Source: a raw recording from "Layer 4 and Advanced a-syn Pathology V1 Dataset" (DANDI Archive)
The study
Alpha-synuclein preformed fibrils, which seed Lewy-like aggregates, were injected into mouse primary visual cortex (V1), and neuronal calcium was imaged there in vivo: Scnn1a-Cre:GCaMP8s mice at 3-6 months after injection, Thy1-jRGECO1a mice at a later stage.

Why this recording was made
It is one of many runs, spontaneous or visually stimulated, collected to follow layer 4 activity. This is a run labelled DG (read as drifting gratings) at 4 months in a live Scnn1a-Cre:GCaMP8s mouse. The file does not say whether it received fibrils or was a control, and stimulus times are not stored. Two-photon imaging; GCaMP8s, mainly in layer 4 excitatory neurons, brightens when they fire and does not label aggregates. Left: fluorescence, fixed contrast. Right: dF/F of the same field against each pixel's 30th percentile in the clip, 0% (black) to +115% (white); speckle is noise, embossed edges are motion. The clip is 59.6 s from mid-run (raw frames 729-1328 of 1500, 10 Hz), four averaged per frame (0.4 s), so brief events are blurred. Rigidly aligned, smoothed, resized; bleaching uncorrected; spatial scale unknown; possibly rotated or mirrored.

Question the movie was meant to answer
Which cells in this field change in fluorescence during the run, when, and are the changes isolated or shared between cells?

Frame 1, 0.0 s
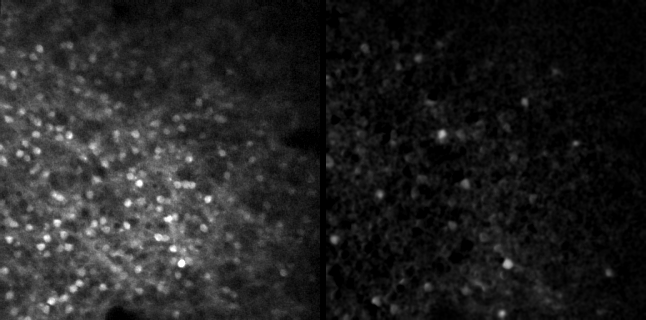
The tissue is primary visual cortex of a live mouse, where layer 4 excitatory neurons receive visual input from the thalamus, amplify it through local recurrent connections and pass it mainly to layer 2/3. When one of these neurons spikes, calcium enters and GCaMP8s brightens quickly, then dims over some hundreds of milliseconds as calcium is cleared. In healthy V1, a drifting grating drives cells tuned to its orientation, while arousal and locomotion can shift many cells together. The run asks whether activity here is private or shared; fibril-seeded synuclein could alter that balance, but this animal's treatment is unknown and aggregates are invisible.

At this moment the network is sparsely active. Of the many labelled somata, only a scattered dozen or so stand clearly above their own baselines, with silent neighbours between them. The neuropil, a mesh of labelled dendrites and axons, is only mildly raised, by about 8%, so any shared drive is weak beside the active cells. The brightest soma is also among the most elevated, yet many other bright cells show no rise, so raw brightness partly reflects indicator level and resting calcium. Labelled cells thin out toward one corner, probably because the plane leaves the densely labelled layer or signal is lost there. The sharp dark gaps at the edges are probably blood vessels.

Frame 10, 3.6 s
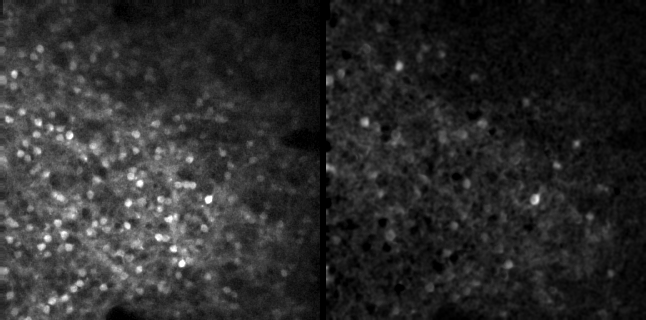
Individual layer 4 neurons take turns being active while a weaker, shared signal rises around them. The most elevated mid-field soma at the start fades within about a second. A second cell is bright at 0.8 s and fades by about 2.4 s, while one near the thinning edge of the labelled population stays elevated from 0.8 s to the end, probably through repeated spiking. Another, toward the sparsely labelled side, brightens only at 3.2 to 3.6 s. Such staggered timing suggests largely private drive.

The neuropil sinks to baseline or below at 1.2 to 1.6 s, then jumps by about 15% within one 0.4 s frame at 2.0 s, across the whole field, and stays raised. Its mesh of labelled dendrites and axons could be reporting shared input, and the patchy rise around the late-brightening cell fits local activity. Many somata look like dark holes in the mesh, but hardly any of them actually dim; most gain some light from the surrounding neuropil. They are silent cells standing against a brighter background.

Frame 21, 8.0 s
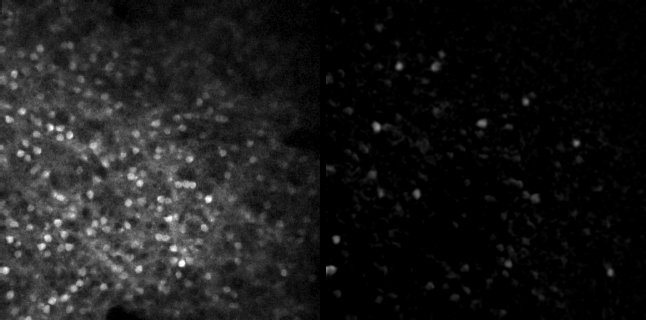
Layer 4 firing passes between small sets of neurons on top of a shared signal that swells and then collapses. The thinning-edge cell that was still elevated at 3.6 s has largely faded by 4.8 s. By then a mid-field soma has switched on, and the already bright soma near the lower vessel-like gap has risen further. These two dim over the next few seconds, too slowly for one GCaMP8s transient, so spiking probably continued. An isolated cell at the sparse margin brightens by 5.6 s, and two adjacent cells near the thinning edge are strongest at 6.4 to 6.8 s. Neighbours may share input, but one joint event cannot show it.

The neuropil eases at 4.0 s, peaks again at 5.6 s, when it spreads broadly on the sparse side, and reaches baseline or below by 8.0 s, while scattered somata remain elevated. The long rise therefore has two peaks, at 3.6 and 5.6 s. Embossing from motion limits readings at 5.2 and 7.2 s. Grating offset or falling arousal could explain the drop, but neither was recorded.

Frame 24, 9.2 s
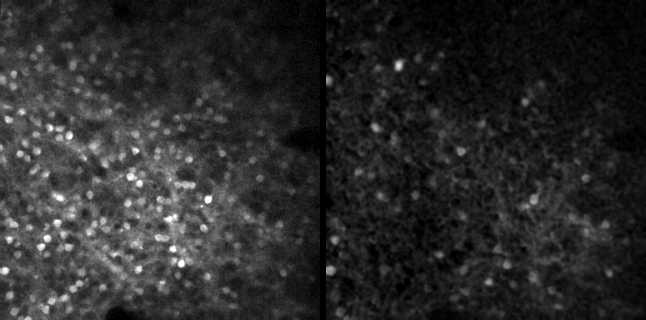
Layer 4 leaves its quiet phase and enters a second shared rise, with a new set of cells joining it. At 8.4 s the neuropil is below baseline and only scattered somata stand out. By 8.8 s it has lifted across most of the labelled region, and at 9.2 s it is stronger, about 20% above the low, especially toward the sparse side, where it forms a fine mesh. A near-simultaneous onset fits common thalamic or recurrent input reaching many dendrites and axons. The dark somata within the mesh are not dimming, so cells lost from focus need not be invoked.

The cells do not follow as one. A mid-field soma switches on at 8.8 s and strengthens, while the very bright soma toward the sparse side and one near the thinning edge rise clearly by 9.2 s. An isolated sparse-side cell fades as the neuropil climbs, so the shared drive is not recruiting everyone. This onset comes nearly 7 s after the first, but that first rise had two peaks, the second only about 4 s before this one builds; a grating cycle is possible, and two rises cannot establish one.

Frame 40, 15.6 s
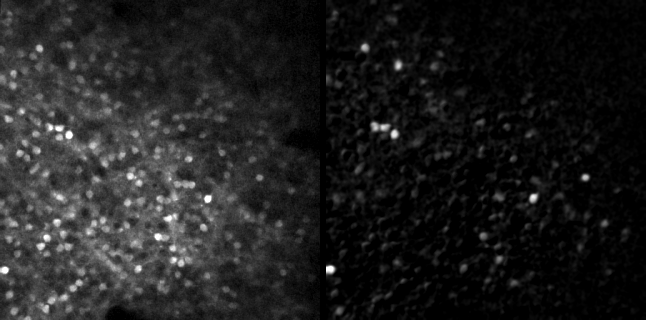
Layer 4 goes through two more shared swells while a few neurons keep firing across them. The second rise is strongest from 9.6 to 10.4 s, most clearly as mesh on the sparse side, and is down to less than half by 12.4 s. A third is up from 12.8 to 14.4 s and, after a brief dip and rebound, has collapsed by 15.6 s. Peaks near 5.6, 10 and 13.6 s lie about 4 s apart, so a repeating stimulus is now a real possibility. Embossing at 12.4 and 15.6 s shows tissue movement, but silent somata keep nearly the same contrast against their surroundings, whereas a change in brightness would scale it; most of the fall is therefore loss of neuropil signal.

Cells relate to these swells differently. An isolated sparse-side cell is strong at 10.0 to 10.4 and 13.2 to 14.8 s and about half as strong at 12.4 s, so it may share their drive. The very bright soma nearby holds steady between the swells, jumps at 14.0 s and stays high through the collapse. Near the thinning edge, one soma strengthens by 13.6 s and its row becomes a bright trio by 15.6 s. That suggests locally shared input, though adjacent cells can also bleed into each other's signal.

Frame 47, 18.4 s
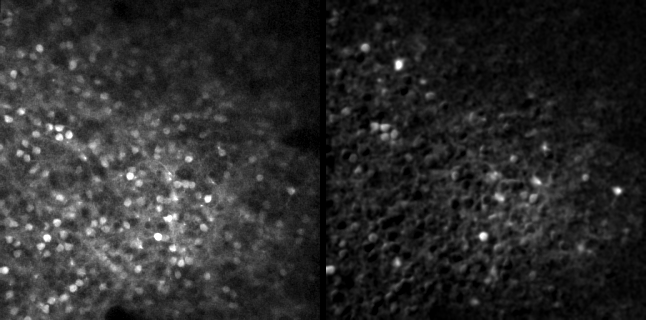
Layer 4 stays near baseline for about 2 s, then enters a fourth shared rise. Through 17.6 s the neuropil remains low while earlier firing decays: the very bright sparse-side soma fades, and the trio near the thinning edge weakens as a fourth neighbour joins it by 16.8 s. That staggered recruitment suggests related local input rather than one synchronous event. Another mid-field soma climbs by 16.8 s, dips, then surges at 18.0 s with the neuropil, so its activity precedes the swell but is probably boosted by it.

The neuropil rises by about 15% within one 0.4 s frame, mainly around mid-field and toward the sparse side. By 18.4 s several small, elongated sources and thin neurites brighten, including a cell with a process at the far sparse margin. Active dendrites could look like this. Refocusing could bring such thin structures into view, but few somata dim as they appear and the pattern of labelled cells stays the same, so it is the less likely reading. This peak follows the third by 4 to 5 s, close to the earlier spacing; a repeating stimulus is plausible, though its times were not stored.

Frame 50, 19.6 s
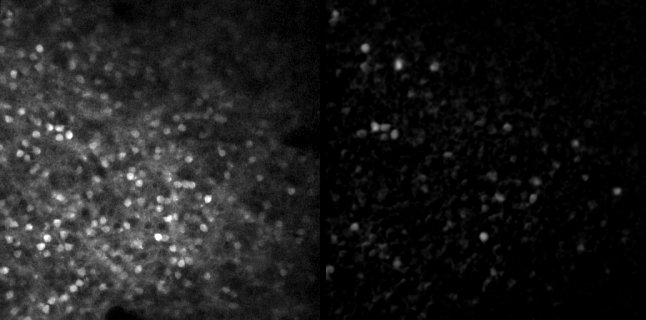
Layer 4's fourth shared rise ends within about 1.2 s, while individual neurons outlast it. The neuropil fades first on the sparse side, keeps a faint lift through 19.2 s, then drops to baseline across the field by 19.6 s. The sparsely labelled corner falls in proportion, so it carries the same shared fluorescence and cannot serve as a blank reference. Silent somata keep their contrast through the drop, which points to withdrawn input more than to dimmer imaging.

The strong soma near mid-field, the far-margin cell and the small elongated sources dim gradually in place, as expected if calcium is being cleared after a burst. The thin neurites also disappear, probably for the same reason, though refocusing could contribute.

Several cells do the opposite: one near the thinning edge and one on the sparse side brighten by 19.2 s and remain visible as the neuropil collapses, suggesting private drive. The neighbouring group stays partly active.

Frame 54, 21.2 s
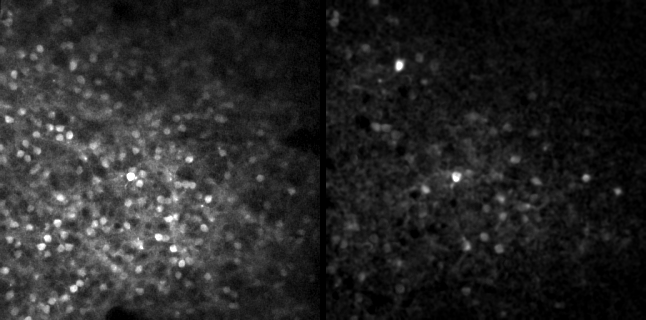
Layer 4 stays quiet for about another second, then enters a fifth shared rise. The neuropil is at or below baseline through 20.4 s, lifts across most of the labelled region by 20.8 s and is stronger at 21.2 s. This onset comes only about 3 s after the fourth, but the low points before each rise, near 8, 12, 16 to 17 and 20 s, keep a spacing close to 4 s. A repeating stimulus with variable response onset explains that better than a wandering arousal state, which may still modulate it.

One mid-field soma switches on at 20.4 s, ahead of the swell. A neighbour first appears as a ring at 20.8 s, as expected of GCaMP8s excluded from the nucleus, then surges by 21.2 s with a short process, which favours real calcium entry over focus shift. Another cell with thin processes also brightens at 21.2 s, as does one on the sparse side.

The persistent thinning-edge cell strengthens from 20.4 s, before the swell, while the nearby group fades through it, so recruitment remains selective.

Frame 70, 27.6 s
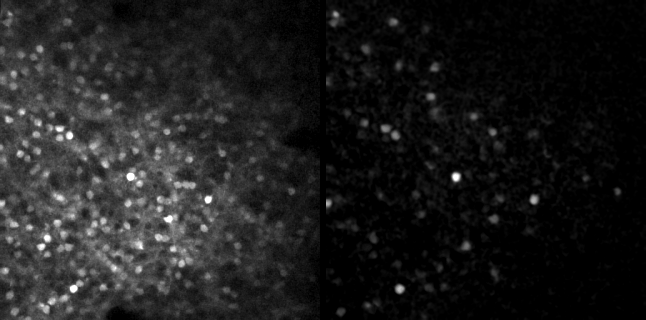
Layer 4 comes out of its fifth shared rise and goes through a sixth while a few neurons stay active across both. The neuropil peaks at 22.0 s, eases without returning fully to baseline, wavers around 24 s, is broadly raised at 25.2 to 26.4 s, and is back near baseline by 27.6 s. The two peaks are again about 4 s apart.

The strong mid-field soma dips at 24.4 s, recovers with the swell and outlasts it. The soma near the lower vessel-like gap switches on by 21.6 to 22.0 s and remains elevated. Such persistence needs repeated spiking, since one GCaMP8s transient would have cleared. The very bright sparse-side soma instead turns on at 22.8 to 23.2 s, between swells, then weakens, which suggests private drive.

A cell with a short process fades between swells and returns strongly with the sixth, so it probably shares their input. Another near the thinning edge also joins with that swell. In the group near the thinning edge, several cells are active at 22.4 s, but a pair dominates by 25.6 s; local recruitment shifts from one swell to the next.

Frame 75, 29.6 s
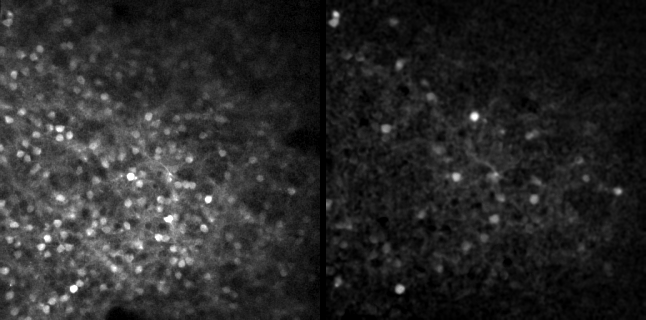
Layer 4 comes out of its trough as one set of neurons takes over from another, with a short burst of shared drive at the end. The neuropil sits at or below baseline at 28.0 s, jumps for a single frame at 28.4 s, is low again by 28.8 s, then lifts broadly at 29.6 s by about 15%. The sparse corner lifts in proportion, as it has with every swell. The later lift falls about 4 s after the sixth peak, so it fits the emerging spacing; the one-frame flicker at 28.4 s does not and remains unexplained.

Individual cells are clearer. A soma near the thinning edge that fired with the sixth swell had dimmed by 28.0 s, fires again at 28.4 s and stays strong through the low neuropil, so it probably keeps spiking by itself. The far sparse-margin cell also brightens then and is stronger by 29.6 s. The strong mid-field soma instead dims at 29.2 s and does not recover as the neuropil rises, suggesting its burst is easing.

At 29.6 s a thin process appears, leading to a small bright source. Calcium in a dendrite of a spiking cell is plausible, but refocusing could also reveal it.

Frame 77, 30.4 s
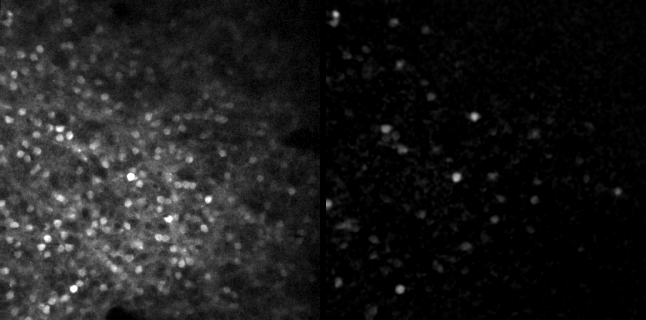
Layer 4's brief lift ends within 0.8 s, leaving individual neurons active above a quiet background. The neuropil weakens at 30.0 s and drops to baseline by 30.4 s. Silent somata lose little contrast as it goes, so the fall is mostly in the neuropil itself and not dimmer imaging. This swell is shorter than those before it, although it came about when the roughly 4 s spacing would place one.

The bright mid-field soma strengthens at 30.0 s and stays elevated through the drop, which favours its own spiking over the shared signal. The thinning-edge soma and the far sparse-margin cell dim gradually, as expected when firing slows and calcium is cleared. On the dense side, a soma strengthens by 30.0 s, with a smaller source appearing beside it.

The thin process vanishes within one frame while its small source lingers. Thin dendrites generally clear calcium faster than somata, but refocusing could do the same.

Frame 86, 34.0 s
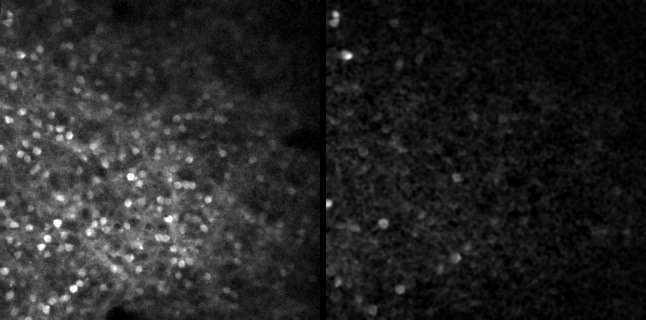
Layer 4 sinks into its deepest trough so far and replaces one active set of neurons with another. The bright mid-field soma and the active soma nearer the thinning edge weaken from 31.2 s to a faint residue, and the far sparse-margin cell is gone by 32.8 s. This decline lasts longer than one GCaMP8s transient, so firing probably tapers off.

By 33.2 s a dense-side soma that was only a faint outline at 32.8 s has switched on, as have a cell nearer mid-field and one close to the dense-side edge. By 34.0 s the edge cell is much the strongest. They start while the neuropil is near baseline, so selective input probably recruits them before any strong shared lift.

The neuropil rises at 31.2 s, falls to about 10% below baseline at 32.4 s and lifts again at 34.0 s, each time across the whole field. That lift comes a little over 4 s after the one at 29.6 s, so the rough spacing holds, with a smaller extra rise between. Silent somata change little in contrast across the trough, so dimmer imaging accounts for only a minor part of it.

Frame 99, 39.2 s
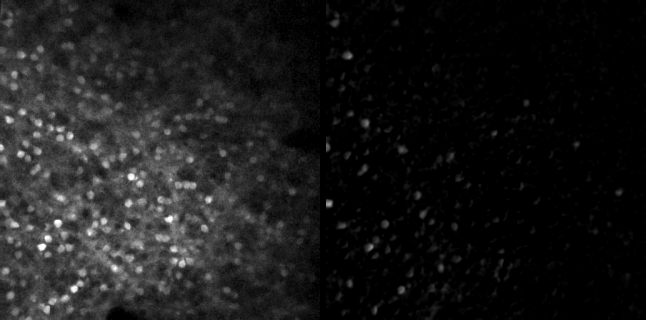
Layer 4 leaves a weak shared lift for a quiet spell, then enters a clear shared swell that collapses by 39.2 s. The neuropil falls at 34.4 to 34.8 s and is at baseline by 36.8 s, then returns as mesh at 37.6 to 38.4 s, peaking about 15% up at 38.0 s. The peak comes 4 s after the last, in step with the earlier ones. The sparse corner climbs by a similar fraction, so the swell covers the whole field, while most somata gain only part of it, as expected if it arises mainly in dendrites and axons.

A few neurons lead the swell: a mid-field soma and a cell with a short process are already bright at 36.8 s, with the neuropil low. The process shows best as the swell builds, probably as calcium enters a dendrite. A dense-side soma strong at 34.0 s fades, then returns with the swell, as if sharing its drive. The cell at the dense-side edge weakens around 36.0 s but stays elevated, so it probably spikes repeatedly.

More somata join by 38.4 s, including isolated sparse-side cells, and some outlast the collapse. Motion limits 35.6 s, and many tiny spots at 39.2 s may reflect displacement, not recruitment.

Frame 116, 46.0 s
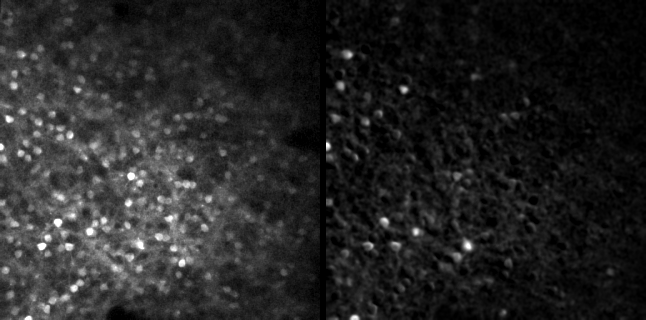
Layer 4 sinks into another deep trough, then recovers with a new active set. By 40.4 s nearly every soma and the neuropil are at or below baseline. One dense-side soma stays visible through it to 41.6 s, so it is probably still firing. A soma near the lower vessel-like gap is already active at 40.8 s and fades after 42.4 s.

The neuropil lifts twice, at 41.2 and 42.4 s, each time by less than 10% and across the field, so this swell is weak and broken. From 44.8 to 46.0 s it builds again, more in the labelled region at first and then more widely.

Recruitment is staggered. A dense-side soma that had been silent through the trough switches on at 44.0 s and surges by 44.8 s, together with a distant cell nearer the thinning edge. By 46.0 s the first has dimmed a little as several somata around it brighten strongly, one with a thin process. Local recurrent excitation or similar tuning could produce this sequence. Motion embosses 43.6 and 46.0 s, but these strong somata also brighten in raw fluorescence.

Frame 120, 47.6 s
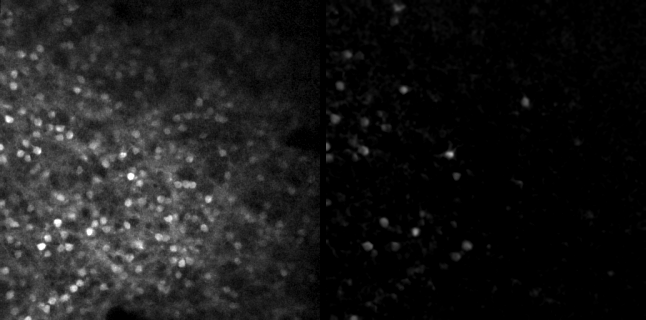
The jointly recruited layer 4 group winds down while other neurons switch on as the shared signal falls. The brightest dense-side soma, the one with a thin process, drops steadily from 46.0 s and its process is lost by 47.6 s, while several somata around it dim over the same period. Their parallel decline suggests that a common drive is being withdrawn. It outlasts one GCaMP8s transient, so spiking probably tapers off rather than stopping at once; one compact soma in the group fades more slowly.

A mid-field soma strengthens by 46.4 s, then fades. Its neighbour appears at 47.2 s and is stronger at 47.6 s, with short processes radiating from it, as expected if calcium rises in soma and proximal dendrites together. A distant cell near the thinning edge also brightens. Both gain strength as the neuropil drops, which favours selective input. The neuropil loses about 10% in that last step over the whole field, the corner included, as the swell that peaked at 46.0 s ends.

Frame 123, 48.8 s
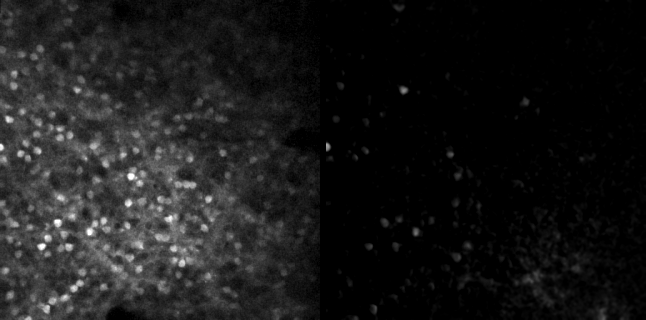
Layer 4 sinks into its deepest lull so far, then a shared signal starts to return in only part of the field. At 48.0 s the neuropil is about 12% below baseline, and from 47.6 to 48.4 s nearly all the elevated somata dim together. Several of them partly recover by 48.8 s. Silent somata lose only a little contrast, so a brief dimming of the image may add slightly, but most of the fall looks like withdrawn input.

The mid-field soma loses its radiating processes by 48.0 s but dims more slowly itself. Thin dendrites clear calcium faster, though their faint signal could also just drop below display. The distant thinning-edge cell fades too, so both had short bursts. A dense-side soma and one at the dense-side edge instead strengthen at 48.8 s, suggesting renewed private drive.

At 48.8 s the neuropil lifts as a patch on the sparse side, sparing the sparse corner and most of the dense side. This argues against uniform brightening and fits local dendritic or axonal input, but uneven focus shift remains possible in a single frame.

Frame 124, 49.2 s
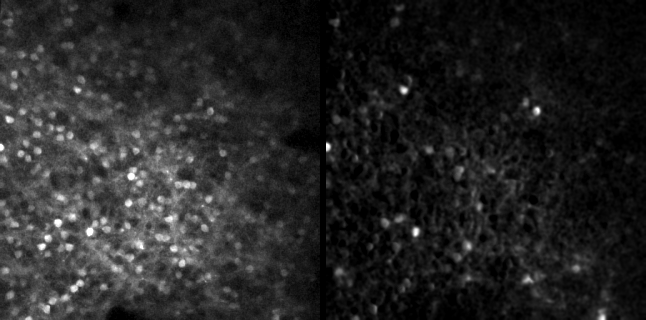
Layer 4's returning shared signal spreads from the sparse-side patch to most of the labelled region within 0.4 s, and several neurons fire strongly with it. The neuropil now forms a mesh around mid-field, about 15% up on the previous frame, with elongated threads that are probably dendrites or axons. The sparse corner rises by a similar fraction, so the swell reaches the whole field; few somata dim, which gives no sign of a focus change, although one could still bring threads into view. The patch now looks more like the leading part of a wider rise than a private local event; one step cannot show a travelling wave.

A soma near the thinning edge switches on from baseline beside a weakly active neighbour that barely changes, so input or excitability differs even between adjacent cells. Two dense-side somata already elevated at 48.8 s surge, probably because shared drive adds to ongoing firing. All three also brighten in raw fluorescence. Within the sparse-side patch, compact sources stand out, probably small somata or dendrites, while some other dense-side and mid-field somata weaken relative to their surroundings. Recruitment therefore remains selective.

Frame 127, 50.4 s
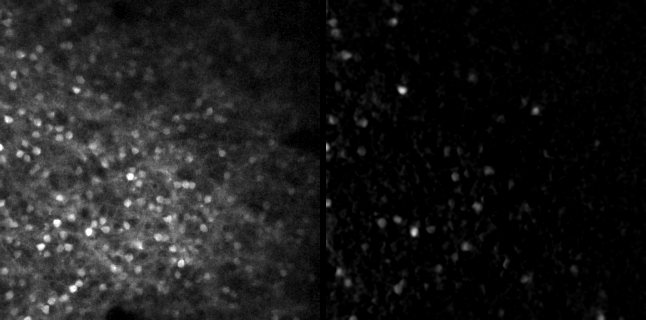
Layer 4's shared rise ends within about 1.2 s, and calcium outlasts it in selected somata. The neuropil mesh falls sharply by 49.6 s, leaving only a few threads. A faint lift lingers at 50.0 s around an active soma low in mid-field, and by 50.4 s almost the whole neuropil is at baseline. The sparse corner falls with it, as in every earlier swell, so the shared input seems to be withdrawn across the field.

The soma near the thinning edge dims stepwise from 49.2 s, as expected when calcium clears after a short burst. Sparse-side sources that rose with the mesh fade over the same period. Two dense-side somata dim much less and are still strong at 50.4 s, so they probably keep spiking without the shared drive.

Weaker activity persists in several mid-field somata, and a faint neighbour appears beside one strong dense-side soma from 50.0 s. That could be local recruitment, but also slight refocusing.

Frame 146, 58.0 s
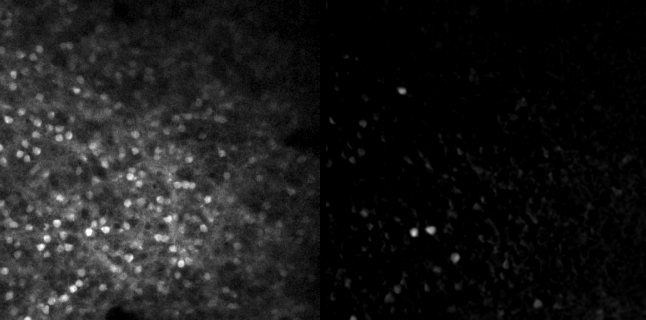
Layer 4 goes quiet after the last shared rise, then a weak swell returns and a small set of neurons carries most of the visible activity. The neuropil is below baseline from 51.2 to 52.8 s, when most somata have faded. It lifts as a faint mesh around mid-field at 53.2 to 53.6 s, about 4 s after the previous peak, and is down again by 54.4 s. The strong dense-side soma dims in the trough but never disappears, and recovers with this lift, so it probably keeps spiking.

Its faint neighbour nearly vanishes in the trough, returns at 53.6 to 54.0 s and is strong by 56.8 to 58.0 s, also in raw fluorescence. That favours local recruitment over slight refocusing, perhaps through recurrent or common input; the bridge between them at 56.8 s could be a neurite or optical overlap.

A sparse-side soma is bright at 55.6 s with a faint, broad neuropil lift, and both are largely gone by 56.8 s. A patch of neuropil then brightens along the lower edge, near a newly active soma, at 56.8 to 57.6 s. Another mid-field soma strengthens by 58.0 s over low neuropil, suggesting selective drive.

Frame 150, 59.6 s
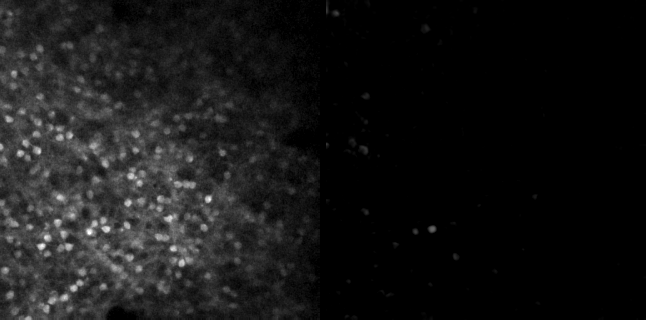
Layer 4 ends the clip in a deep trough, with its last active neurons fading at different rates. At 58.4 s the closely spaced dense-side pair is strong and the mid-field soma peaks. That soma then dims at 58.8 s while the neuropil lifts weakly, so its burst is probably ending on its own. An isolated cell near the thinning edge also fades, while a dense-side soma strengthens.

The lift is gone by 59.2 s, and by 59.6 s almost everything is about 12% below baseline, the corner included. Gradual dimming over the minute, probably uncorrected bleaching, makes late frames look darker, but the last step is too quick for that. Within the pair one cell dims faster than the other, so firing or calcium clearance differs despite their joint activity.

Across the minute, selective bursts lasting seconds sit on a shared neuropil rhythm with a period close to 4.0 s. The same period appears clearly in three other runs labelled gratings, from this mouse and two others, only weakly in a fourth, and not in a spontaneous run of this mouse. Gratings probably pace the shared signal, though stimulus times are missing. The strong bursts of single cells show no such locking as a group, and no synuclein effect can be inferred.

